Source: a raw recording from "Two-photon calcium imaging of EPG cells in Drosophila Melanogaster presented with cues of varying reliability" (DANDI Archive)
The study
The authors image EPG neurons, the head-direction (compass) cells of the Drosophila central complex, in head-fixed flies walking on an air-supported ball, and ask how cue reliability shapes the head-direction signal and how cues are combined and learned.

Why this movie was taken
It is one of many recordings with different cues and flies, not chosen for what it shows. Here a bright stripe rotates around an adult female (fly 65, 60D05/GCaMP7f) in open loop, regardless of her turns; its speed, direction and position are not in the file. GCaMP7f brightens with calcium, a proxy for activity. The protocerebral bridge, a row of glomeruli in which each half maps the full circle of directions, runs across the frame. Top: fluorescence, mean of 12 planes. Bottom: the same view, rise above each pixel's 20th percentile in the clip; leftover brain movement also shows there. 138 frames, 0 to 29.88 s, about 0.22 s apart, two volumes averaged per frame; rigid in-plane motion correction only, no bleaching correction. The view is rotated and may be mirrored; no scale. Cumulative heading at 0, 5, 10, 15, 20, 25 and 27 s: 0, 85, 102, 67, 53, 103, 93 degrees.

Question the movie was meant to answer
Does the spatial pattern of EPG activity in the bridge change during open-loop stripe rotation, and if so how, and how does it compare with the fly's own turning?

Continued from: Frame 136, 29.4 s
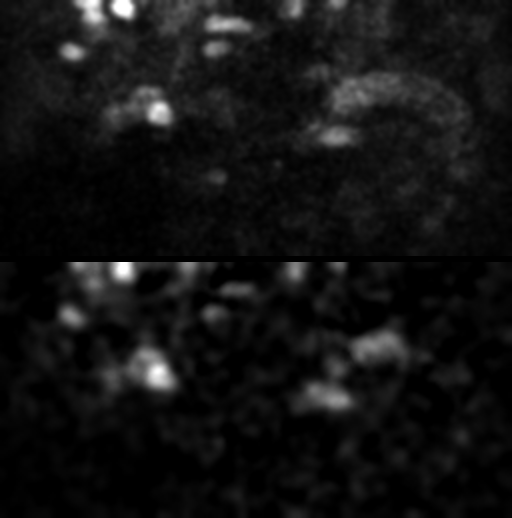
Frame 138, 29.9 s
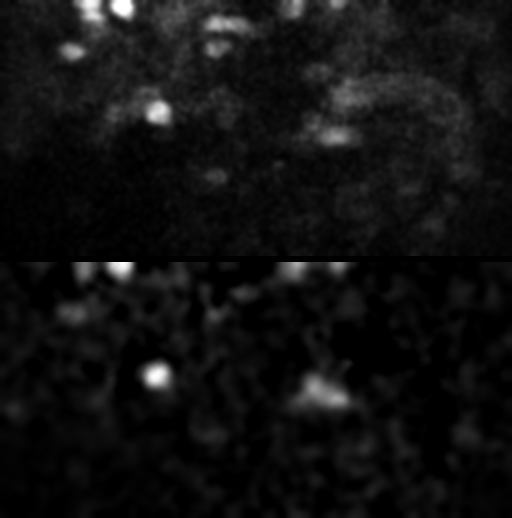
The EPG bump leaves the crest and the clip ends with activity at the medial tip. Crest calcium in the arched half drops to a faint strand by 29.7 s and is gone by 29.9 s, and the opposite half's diffuse patch fades with it, as paired copies should. One compact round spot there persists. It is as sharp as the probable cell bodies, so some earlier opposite-half signal may not have been bump. The tip spreads slightly toward the midline, and a very faint signal rises in the opposite half's dim lateral region, the expected partner. A shift toward the midline is therefore likelier than a simple collapse, though no heading is available to match it.

Across the clip, the bump moves between crest, lateral arm and medial tip without rotating steadily, so steady stripe tracking is unsupported. Self-motion fits better. The two largest turns, 109 degrees between 1 and 2 s and 96 degrees between 21 and 22 s, each came with a shift to the tip and on to the far lateral end, and smaller opposite turns with a return or a lateral lean. The match is imperfect in the first second, at 20.1 s and from 24 to 27 s, where drift, changing drive or the stripe may act.

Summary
EPG neurons form a ring network. From other work, recurrent excitation and broad inhibition sustain one activity bump, PEN neurons shift it during turns [PMC5440168], and ring neurons tie it to visual cues. Each bridge half shows a copy [PMC9477501].

Here the bump moved among three places in the arched half: crest, lateral arm and medial tip. It left the crest for the tip by 1.5 s, with the far lateral end joining at 1.5 to 2.0 s, and was back at the crest by 4.1 s. It alternated between tip and crest until 6.8 s, then stayed mostly at the crest until 15.7 s, with lateral leans near 10.7, 11.8 and 14.6 s. Brief exchanges with the tip came at 8.5, 16.4 and 20.1 s, and the strongest lateral lean at 18.3 to 18.8 s. From 21.6 to 24.0 s it sat at the tip and far lateral end. It was split until 26 s, compact at the crest by 27.5 s, and back at the tip at 29.9 s.

The opposite half showed the matching patch and, during lateral leans, a matching medial extension. When the tip was active a very faint signal rose where that half's dim lateral end should lie, and different probable cell bodies brightened. Tip activity is therefore mostly a real bump position, not brain movement.

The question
Yes, the EPG pattern changes. Its position shifts back and forth, and its strength and width vary. It does not rotate steadily in one direction.

It follows the fly's own turning in part. Heading sampled every second and the balance of tip against crest correlate from 2 to 27 s (r about 0.76), and their second-to-second changes also agree (r about 0.7; at most 0.36 when shifted in time). Turns of 109 degrees between 1 and 2 s and 96 degrees between 21 and 22 s came with shifts to the tip; turns back came with returns to the crest, and the lowest heading after the first second, 26 degrees at 19 s, with the strongest lateral lean. The match fails in the first second, at 20.1 s and from 24 to 27 s. The stripe's position is unknown, and if she turned with it both inputs would agree, so the stripe's share cannot be assigned.

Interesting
1. Two large turns in the same direction carried the bump to the same place, the medial tip, and then onto the far lateral end. This suggests self-motion dominated the stripe at these moments. Confidence is moderate: it is one short clip. Comparing the logged stripe position, and silencing PEN neurons, would test it.

2. From 24 to 27 s her heading stayed within 10 degrees while the bump went from split across tip, crest and lateral end to compact at the crest. The stripe may have pulled the bump, or its offset from heading may have drifted. Confidence is low. Stripe position and imaging of the ellipsoid body, where the whole ring is visible, would separate these.

3. Calcium reached neighbouring glomeruli before the crest regained strength (18.1 s in both halves, 27.9 s in the arched half). An asymmetric input, such as PEN drive, may arrive before recurrent amplification. Confidence is low to moderate. Faster EPG and PEN imaging would test this.

